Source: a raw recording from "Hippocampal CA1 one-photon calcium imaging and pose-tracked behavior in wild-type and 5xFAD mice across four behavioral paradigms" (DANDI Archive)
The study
A collection of miniscope recordings from dorsal hippocampal CA1 of mice in three open-field paradigms and a contextual fear task, meant for asking how CA1 cells represent place, movement, objects and context across days, genotypes and treatments.

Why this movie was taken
It is one of many recordings, not chosen for its content. Wild-type female H27, 8 months, moves freely in a 44 x 44 cm arena with four fixed objects, day 3 of 4. Virally expressed GCaMP6s brightens as calcium rises in active neurons; one-photon imaging through a GRIN lens. Left: fluorescence, fixed contrast. Right: local rise above each pixel's 30th percentile, diffuse background subtracted, black 0 to white +20% dF/F; field-wide changes show only on the left. 178 frames, 0-59.43 s, about 0.34 s apart, each averaging 10 raw frames; 2.53 µm pixels; rigid motion correction; lossy compression; bleaching uncorrected. The clip starts 237 s into the session. The mouse is not shown. Scored behaviour: corner 0-40.4, 48.8-50.3, 54.4-59.4 s; rearing 17.7-19.2 s; object 2 38.3-39.5 s, object 3 40.3-41.6 s, object 1 59.3-59.4 s; centre 42.3-43.9 s; mean speed 1-2 cm/s until 40 s, then 1-6 cm/s.

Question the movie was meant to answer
Which spots change in fluorescence, when and where, and do changes coincide with the scored position, movement, rearing or object visits?

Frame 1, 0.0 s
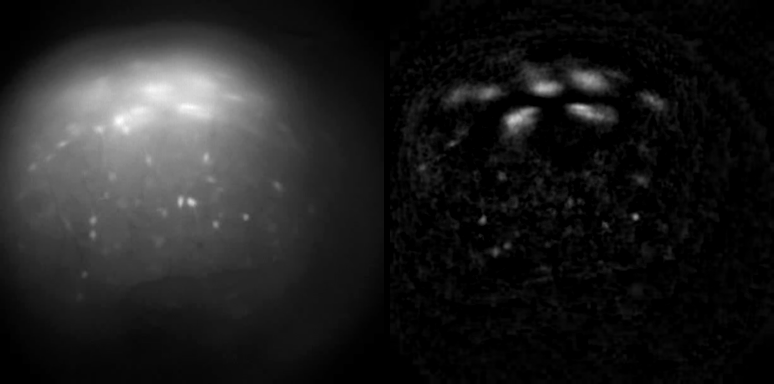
The system is a population of neurons in dorsal CA1, probably mostly pyramidal cells, in a freely moving mouse. Known input from CA3 and entorhinal cortex drives these cells to fire sparsely, often in bursts, at particular places or near particular objects. Spikes open voltage-gated calcium channels, and GCaMP6s reports the calcium rise, decaying over a second or more, so brief bursts become longer glows and single spikes may be missed. The recording asks which cells become active as the mouse rests in a corner, rears, then leaves and meets objects.

At the start the mouse is in a corner, moving slowly, and activity is sparse. Several broad, elongated patches along one edge of the field stand above their own baselines. They are far larger than one soma, so they probably combine out-of-focus cells and neuropil, stretched by the lens edge; the dark gaps between them may come partly from background subtraction. In the central field, a few soma-sized spots are modestly elevated. The close pair that shines brightest there in raw fluorescence is barely raised, suggesting high resting fluorescence or dense indicator rather than current firing. Thin dark lines are probably blood vessels. One frame cannot show whether any signal is rising or decaying.

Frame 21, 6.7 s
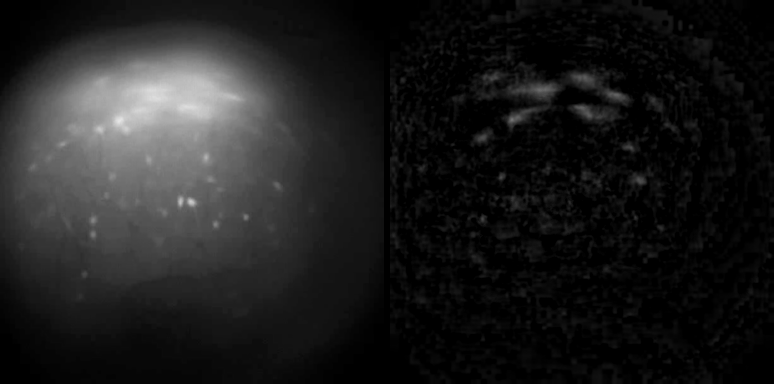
A small group of CA1 cells fires briefly and falls quiet again while the mouse stays in the corner, barely moving. Between 1.3 and 2.4 s several soma-sized spots in the central field, and a blurred cluster nearer the lower part of the field, rise together above baseline. They are fading at 3.4 s and nearly gone by 4.4 s, a decay that fits calcium clearance and GCaMP6s unbinding after short bursts. No scored behaviour changes then, so the trigger is unknown. A sharp-wave ripple, known during immobility, is one guess that fluorescence cannot test; voltage imaging in mice exploring a new maze also found synchronous CA1 ensembles outside ripples recorded in the opposite CA1 [PMC12517686]. Raw fluorescence steps up across the whole field at 1.3 s and a thin process becomes clear by about 2 s, so a small focus shift may add to the weaker rises. Two cells raised from the start fade more gradually.

The large edge patches mostly dim over several seconds, but not in unison: one neighbouring stretch brightens by 2.4 s, and a new patch appears beside the group by 4.4 s, then weakens. This staggered timing favours separate local sources, probably overlapping out-of-focus cells and neuropil, over a single shared signal, though small focus shifts could contribute. The bright central pair stays bright without a sustained rise, supporting high resting fluorescence.

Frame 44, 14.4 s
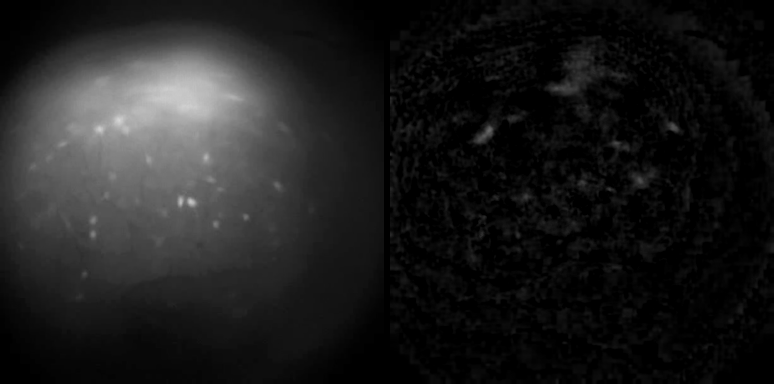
A second, more staggered bout of activity passes through CA1 while the mouse stays in the corner. One cell beside the central field, weakly raised at 6.7 s, brightens again at 9.4 s as a few others become faintly active. It then fades as several soma-sized spots lower in the field brighten at 10.1 s, and a different central cell peaks at about 10.7 s. Some of the lower spots persist or strengthen at 11.8 s, and most are nearly gone by 13.1 s. Peaks spread over more than a second suggest different cells bursting in turn rather than one synchronous discharge. The first cell rises again at 14.4 s, so it probably fires in repeated bouts. No scored behaviour changes, so the driver could be internal or an unscored movement.

The edge sources also part ways: most dim, one near the middle peaks around 11.8 s then becomes more diffuse, and compact signals on both flanks outlast the central group. This strengthens the case for separate local sources, though the changing patch shapes at 14.4 s could partly reflect a focus shift.

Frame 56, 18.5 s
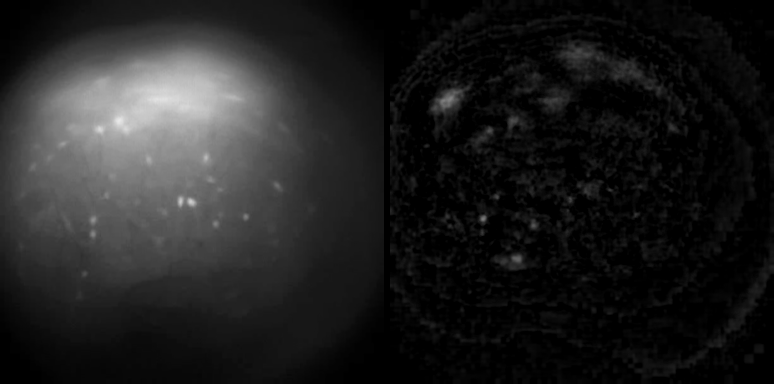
The active set of CA1 sources changes around the time the mouse rears (scored from 17.7 s), though most of the change starts before. The repeatedly active cell beside the central field peaks near 15.1 s and fades by about 17 s, while a broad edge source peaks at 15.8 s and declines more slowly. By 17.1 s, a blurred lower cluster and a soma-sized cell nearby have risen; the cluster strengthens through 18.5 s. A large flank source is faint at 17.1 s, clear by 17.5 s and still strengthening at 18.5 s.

The flank source therefore begins at or slightly before the scored rear and grows during it, so preparatory movement or input arriving as the animal starts to rise could drive it; one rear cannot show that its cells encode it. The earlier cells may reflect the same preparation, which scoring could miss, or unrelated internal firing. The soma-sized cell already has bright resting fluorescence, and new fine arcs around the rim suggest slight tissue motion, so a small shift could explain some of its rise. The cluster, which has no bright resting cell beneath it, is stronger evidence for new activity.

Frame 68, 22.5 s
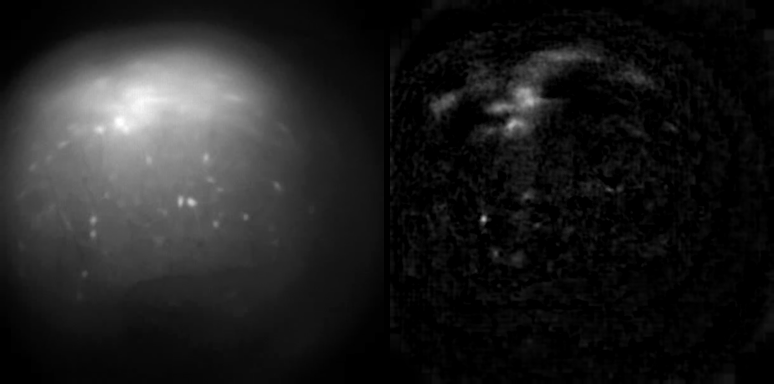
CA1 activity moves to a new local group within a second of the rear ending (19.2 s), while the mouse stays in the corner. The flank source is strongest near 19.1 s, then fades slowly, and the lower cluster is largely gone by about 21 s. This decline after the rear fits calcium clearance but does not establish rearing tuning. A broad glow along the outer edge also grows from about 18.8 s, during the rear, and outlasts it.

A compact source inside the bright edge is faint at 19.5 s, clear by 19.8 s and peaks around 20.8-21.2 s. Two neighbours climb from about 21.5 s and strengthen by 22.5 s. Raw fluorescence brightens there too, with a surrounding glow, so background subtraction did not create the rise. The staggered onsets suggest separate cells or small clusters, blurred by scatter and defocus, probably bursting in succession; shared input or an unscored movement could drive them. Also at 21.5 s, a soma-sized source in the lower flank rises weakly, with a matching raw spot where no resting cell is visible, and has partly faded by 22.5 s.

The soma-sized cell stays raised even as the rim arcs weaken, making tissue motion a less likely explanation. Continued firing is plausible, though a lasting focus change remains possible.

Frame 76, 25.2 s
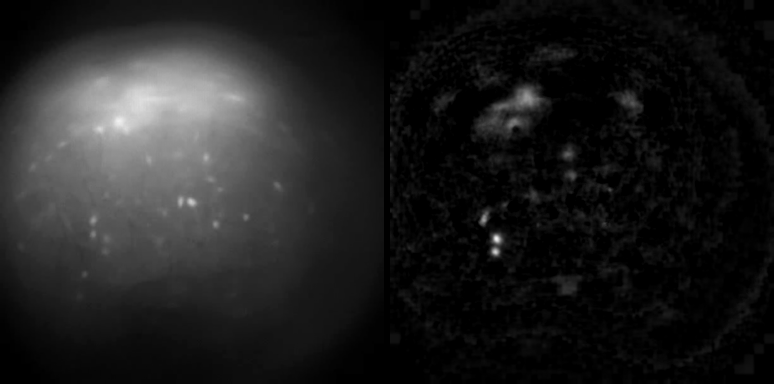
CA1 activity shifts from the edge group to a chain of discrete cells, while the mouse stays in the corner with no scored change in behaviour. A cell near the persistently raised soma brightens by 22.8 s and strengthens by 23.5 s; its immediate neighbour becomes equally strong by 23.8 s. Both also emerge as spots in raw fluorescence, supporting real calcium rises. A blurred central source likewise leads a second one beside it. Two weaker cells between these groups appear around 23.5 s and largely fade by 24.8 s, whereas the bright pair declines more slowly, probably because its cells fired longer or stronger bursts. Staggered onsets within about a second suggest shared excitation recruiting cells at different moments, though an ordered sequence would need repeats.

The edge group dims slowly. One source is a ring around a bright resting spot, so its rise may come from surrounding out-of-focus tissue rather than that cell, weakening the earlier reading of neighbouring cells bursting in succession.

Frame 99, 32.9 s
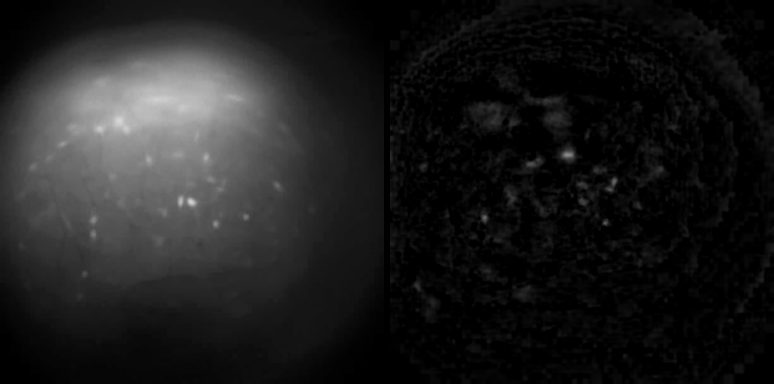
The CA1 pair that led the last bout falls to less than half its peak by 26.5 s, while the edge group dims more gradually. Two other central cells fire in turn: one, with no resting cell beneath it, peaks at 25.9 s and halves within about a second, and the next rises at 26.2 s and lasts longer. The clearest new activity then comes from a compact source in the upper central field, which rises steeply at 29.2 s, peaks at 29.5 s and still holds about 60% of that peak at 32.9 s. It lies where a weaker, blurred source was raised at 25.2 s, so probably the same cell or small cluster fired again, more strongly. A matching rise in raw fluorescence supports a real calcium signal, and decay this slow suggests further spikes. A separate diffuse patch nearby also strengthens by 30.2-31.6 s.

Many scattered spots are less certain. They brighten around 27.9-28.9 s, weaken at 30.2 s and partly return at 31.2-31.6 s. Raw fluorescence steps up across the whole field at 27.9 and 31.2 s, and several of the spots overlie bright resting cells. Slight tissue motion or refocusing could therefore mimic shared firing. The persistently raised soma weakens and recovers with them, making continued firing there less secure. The mouse remains in the corner, so no scored behaviour explains the change.

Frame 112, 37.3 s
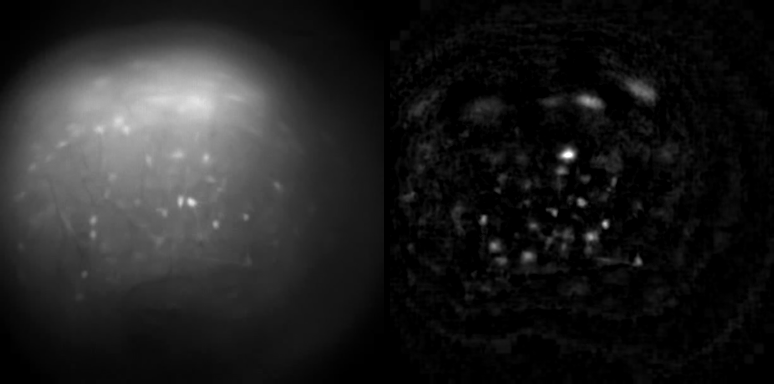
One CA1 source fires strongly, then a wider set of cells joins it while the mouse is still scored in the corner. The compact upper-central source jumps by 33.6 s to the display ceiling, with a matching spot in raw fluorescence. Its halo shrinks by 34.9 s and the core narrows by 37.3 s, fitting a strong burst followed by slow calcium clearance, perhaps prolonged by further spikes. A cell lower in the central field rises separately, around 34.2-34.9 s.

By 35.9 s many soma-sized spots appear across the central and lower field, and two edge sources follow at 36.6 s and strengthen. This precedes the object 2 visit (38.3 s), so approach or unscored movement could drive it, but one visit cannot show object coding. Vessels and a small triangular structure also sharpen in raw fluorescence, so refocusing probably contributes. Lower spots without clear resting cells, which rise and fade at different times, are better candidates for real firing.

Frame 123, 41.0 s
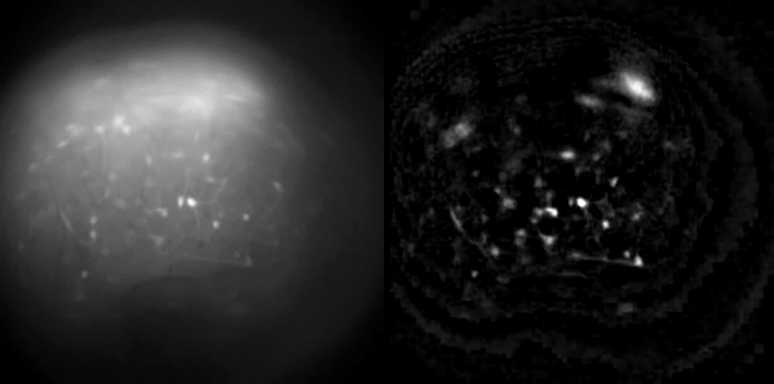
Different CA1 sources take over as the mouse passes object 2 and then reaches object 3, while the earlier burst dies away. The upper-central source fades slowly, fitting calcium clearance, and the blurred lower spots mostly fade by 39.3 s. A cell just below that source rises abruptly at 37.6 s, before the object 2 visit (38.3-39.5 s), and halves in little over a second. Two adjoining lower sources, with no resting cell beneath them, then light up together by 39.3 s, in the last moments of that visit, with matching raw spots. They are fading by 40.0 s and down to about half by 40.3-40.6 s, probably a short burst. One edge source, modestly raised since about 36.6 s, climbs again from 39.6 s and nearly doubles by 41.0 s, with brightening in raw fluorescence. This second rise starts before the mouse is scored at object 3 (40.3 s) or out of the corner (40.4 s), so approach, place or movement input could drive it; one pass cannot separate them.

The sustained rise of the brightest resting cells is less convincing. It comes as the triangular structure and thin, process-like lines sharpen in raw fluorescence, so a lasting focus shift probably contributes.

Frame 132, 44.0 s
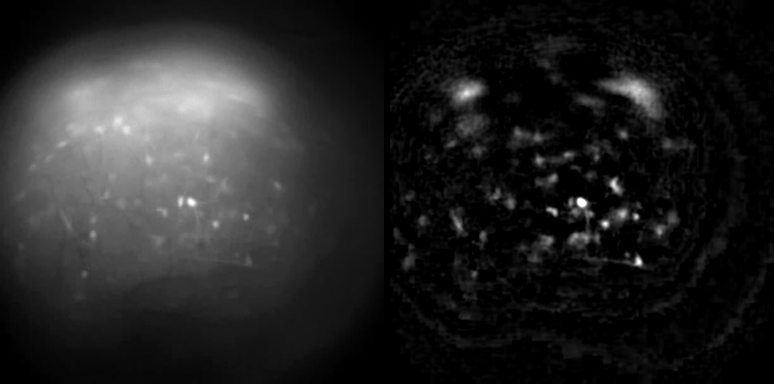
CA1 activity shifts to a second edge source as the mouse leaves object 3 (41.6 s), moves along the wall and enters the centre (42.3 s). On the flank opposite the source that rose near object 3, a separate patch is faint by 41.6 s, clear by 42.3 s and still strong at 44.0 s. The older source dims and spreads into a broad patch over the same period. These opposing trends favour separate local populations. The new rise begins before the scored centre entry, so changing position or movement could drive it, but one crossing cannot establish place tuning. Raw fluorescence across the whole field also peaks near 41.6 s, in the fast stretch of this run (6 cm/s on average), which neuropil activity, tissue motion or blood flow could produce.

A small cluster beside the brightest resting pair strengthens at 41.6 s and fades by 43.0 s, consistent with a short burst, while the upper-central source keeps decaying. Between 42.3 and 43.0 s, many blurred spots change across the field. The triangular structure and one thin process weaken, while vessels and a process below the brightest cell become clearer in raw fluorescence. Meanwhile the soma in the lower flank that stayed raised for most of the corner stay loses much of its raw contrast, although its close neighbour does not. This probably reflects another focus shift, perhaps from the mouse's movement, so these spots are not secure evidence of population firing.

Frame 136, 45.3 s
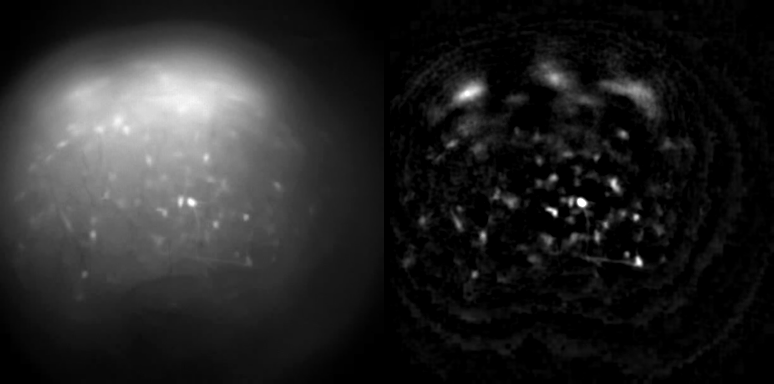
A third CA1 edge population becomes active after the mouse leaves the centre (43.9 s) and runs along the wall (scored from 44.0 s, about 6 cm/s). Between the two flank sources, a faint patch at 44.3 s climbs steadily and is distinct by 45.0-45.3 s. Meanwhile the flank source that rose near object 3, now a broad patch, declines slowly, and the opposite flank source, which rose as the mouse entered the centre and then dimmed slightly, brightens again by about 44.7 s. The broad glow along the edge also rises in raw fluorescence, so wider neuropil or out-of-focus activity may contribute. Changing position or movement could recruit these populations, but one passage cannot show which.

A soma-sized source just above the brightest resting pair jumps by 44.3 s, stays strong at 44.7 s and is down to about half by 45.3 s, probably a brief burst. Elsewhere, blurred spots shrink or weaken as the triangular structure and its thin process sharpen. The focus is probably shifting back, supporting the earlier caution about those spots.

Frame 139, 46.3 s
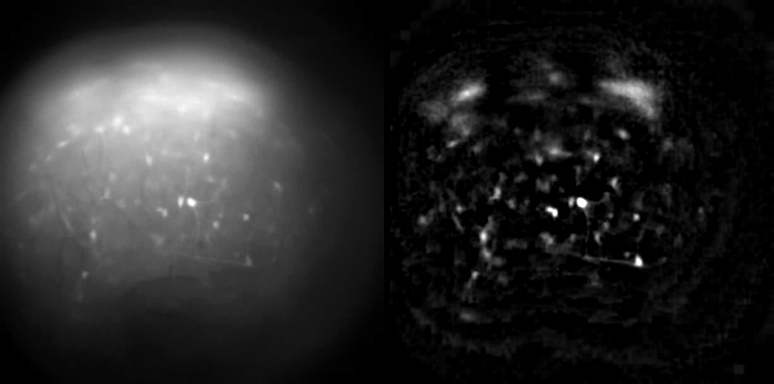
The balance among the CA1 edge populations shifts again as the mouse runs along the wall. The middle source peaks at 45.3 s and has lost about a third of its signal by 46.3 s, a decline that fits calcium clearance after brief firing. The broad flank patch on the side that rose near object 3 reverses its slow decline and strengthens from 46.0 s, while the opposite, more compact flank source fades and spreads. These opposite trends again argue against one shared signal, and renewed firing in the broad patch is plausible. Changing position along the wall could drive it, but no scored event marks the switch. Raw fluorescence across the whole field peaks at 46.0 s, after the faster running, so a widespread signal or tissue motion lies on top of the local changes.

A blurred source in the upper central field emerges at 45.7 s and holds through 46.3 s, probably an out-of-focus group becoming active. A nearby cell rises alongside it, less securely because it overlies a bright resting spot. From 46.0 s a side process of the brightest cell and thin processes in the lower flank also become clearer. Such widespread sharpening fits refocusing better than dendritic calcium spread, so refocusing may contribute to the other rises.

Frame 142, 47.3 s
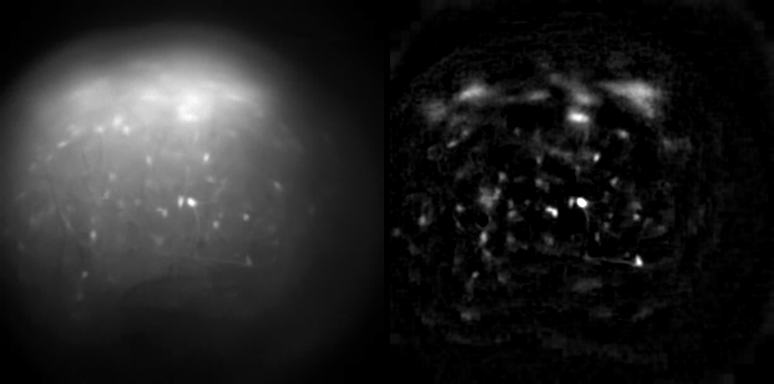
A compact CA1 source just inside the bright edge becomes strongly active as the mouse continues along the wall (scored again from 46.9 s). It is faint at 46.7 s, clear by 47.0 s and brighter still at 47.3 s. A more diffuse neighbour on its outer side rises alongside it, and raw fluorescence brightens at the same place, while the field as a whole is dimming, so a real calcium rise is likely. The fast onset fits a burst in a few cells blurred by scatter, with the neighbour either co-active or partly receiving spread light. The mouse is next scored in a corner at 48.8 s, so changing position or movement could drive the burst, but one passage cannot separate them.

A diffuse cluster on one side of the central field also grows by 47.0 s, then weakens slightly. The blurred upper-central source fades over the interval, consistent with brief activity. Because the brightest cell's side process fades too, a focus change may contribute to these weaker signals, but it explains the compact source's local, steep rise poorly.

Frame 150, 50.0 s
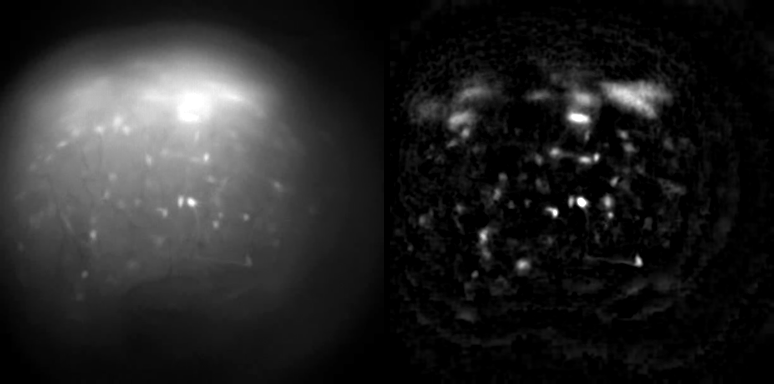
Several CA1 sources are recruited in quick succession just before and during the mouse's brief corner visit (scored 48.8-50.3 s). The compact source inside the edge strengthens sharply by 48.3 s and stays high, with matching raw brightening, suggesting sustained or repeated firing. Also by 48.3 s, a source abruptly lights up beside a bright resting cell in the upper central field, and another appears just inside the more compact flank source. The upper-central source is strongest around 48.7 s, then fades, while a spot joined to it by a thin band brightens through 50.0 s. The band could be a process or blurred neighbouring cells.

A source beside the brightest resting pair builds through 50.0 s, and a lower one without a bright resting cell appears by 49.7 s, as the broad flank patch strengthens. Because the first rises precede corner entry, approach, position or speed could drive them; one visit cannot show corner coding. The triangular structure dims and resharpens, so refocusing may contribute to weaker changes.

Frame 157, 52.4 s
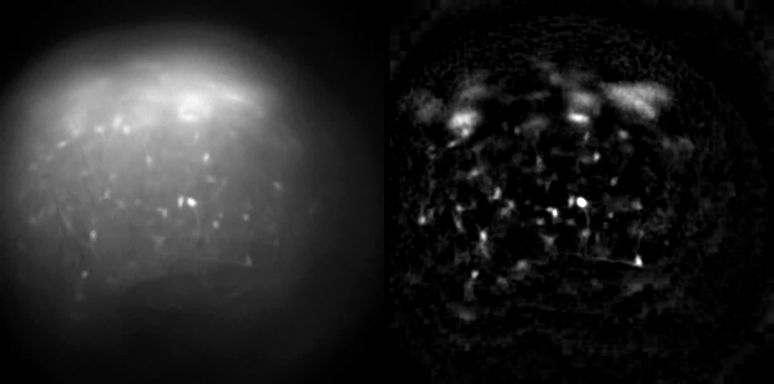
CA1 edge populations reach their strongest combined signal as the mouse leaves the corner (corner scoring ends at 50.3 s) and runs along the wall, while the central sources of the corner visit subside. The broad flank patch and the diffuse neighbour behind the compact edge source peak at 50.7 s, and raw fluorescence across the field peaks with them. On the other flank, the source that appeared just inside the compact patch at 48.3 s grows from 50.0 s to a plateau at 51.0-52.0 s, while that older patch keeps dimming. The timing fits the return to faster movement (about 6 cm/s on average), but a change of place, tissue motion or blood flow could contribute, and one exit cannot show tuning.

The banded upper-central sources weaken progressively, and the lower source without a bright resting cell is down to about half by 51.0 s, both consistent with calcium clearance. The compact source inside the edge declines only slowly, so longer or repeated firing is likely there. A small source below the brightest resting pair rises at 50.4-50.7 s and halves by 52.0 s, probably a short burst, since no resting cell lies beneath it.

By 51.7 s, the brightest cell's descending process and small branched structures nearby sharpen in raw fluorescence. Refocusing probably contributes to these changes, and perhaps to the loss of the upper-central band, so its fading is not secure evidence of calcium decay in a process.

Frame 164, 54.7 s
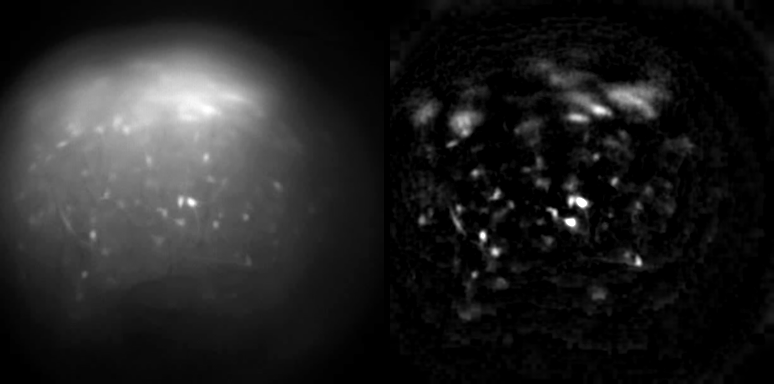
Two CA1 sources become strongly active almost together while the mouse moves along the wall, before it is scored back in a corner at 54.4 s. A soma-sized source just below the brightest resting pair, which had risen weakly at 50.7 s and was still faint at 52.4 s, jumps by 52.7 s to the display ceiling and is still high at 54.7 s, with a matching new spot in raw fluorescence. The abrupt onset and long plateau fit a strong second burst, with slow GCaMP6s decay or further spikes prolonging the signal. Beside the compact source inside the edge, a separate source starts to rise in the same moment, is clear by 53.1 s, stays strongest around 53.4-54.4 s and then dims. Raw fluorescence brightens there too, while its older neighbour slowly declines, so these are probably distinct cells or small groups. Approach to the corner or speed could drive both, but one entry cannot show tuning.

An upper-central spot peaks at 53.1-53.4 s and weakens from 53.7 s, consistent with a brief burst. The dimmer resting cell of the brightest pair rises by 53.7 s, less securely because processes nearby fade and resharpen, suggesting continued focus shifts.

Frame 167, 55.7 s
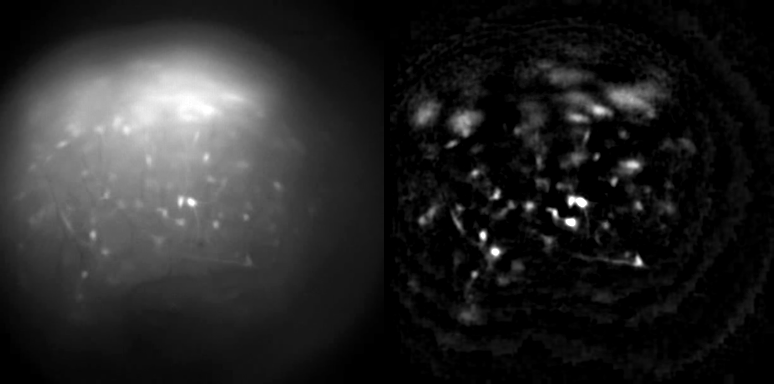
Three CA1 sources become active at different moments while the mouse is back in the corner (scored from 54.4 s). In the lower flank, a soma-sized source already raised at 54.7 s strengthens abruptly by 55.1 s and stays high through 55.7 s, while the bright cell beside it changes little. It lies where the second cell of the close pair fired at 23.8 s, and no resting spot is visible there between the two episodes, so the same cell probably bursts again, also in a corner, though the scoring does not say which one. Then a blurred, elongated source appears by 55.7 s between the central field and one flank, where no bright resting cell lies, and a soma-sized source on the other side of the brightest pair jumps in the same frame. Their steep, isolated onsets fit bursts in single cells or small groups, though one frame cannot show how long they last. The cell below the brightest pair stays high, while the compact edge sources dim, consistent with calcium clearance.

The triangular structure's long process and the brightest cell's descending process sharpen together by 55.7 s, and raw fluorescence rises across the field, probably through refocusing or tissue motion. This could add to weaker changes but explains poorly a spot that appears where none was visible. Nothing scored marks these onsets.

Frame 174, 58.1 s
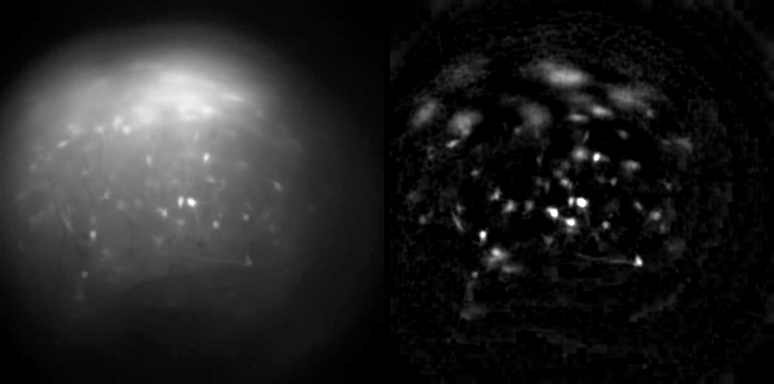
CA1 activity passes to new central sources while the mouse stays in the corner, as the last burst clears. The blurred, elongated source between the central field and flank fades progressively after 56.1 s, halving in two to three seconds, which fits calcium clearance after brief firing. An upper-central spot is bright by 57.1 s and stays high, and a blurred source beside it peaks around 57.4-57.8 s. A source next to the cell below the brightest pair strengthens by 58.1 s as that cell dims in raw fluorescence. These opposing trends favour separate local firing, though the upper-central spot overlies a bright resting cell.

The middle edge population strengthens by 57.4 s while the flank patch weakens, so the edge sources again part ways. The mouse is next scored at object 1 at 59.3 s, so internal drive or unscored movement could recruit these cells.

The lower-flank cell that fired at 55.1 s declines steadily to less than half by 58.1 s, again as expected of calcium clearance, while a blurred patch beside it rises at about 57.4 s and gives that area a diffuse look. The patch is probably an out-of-focus neighbour, although a focus shift could also produce it.

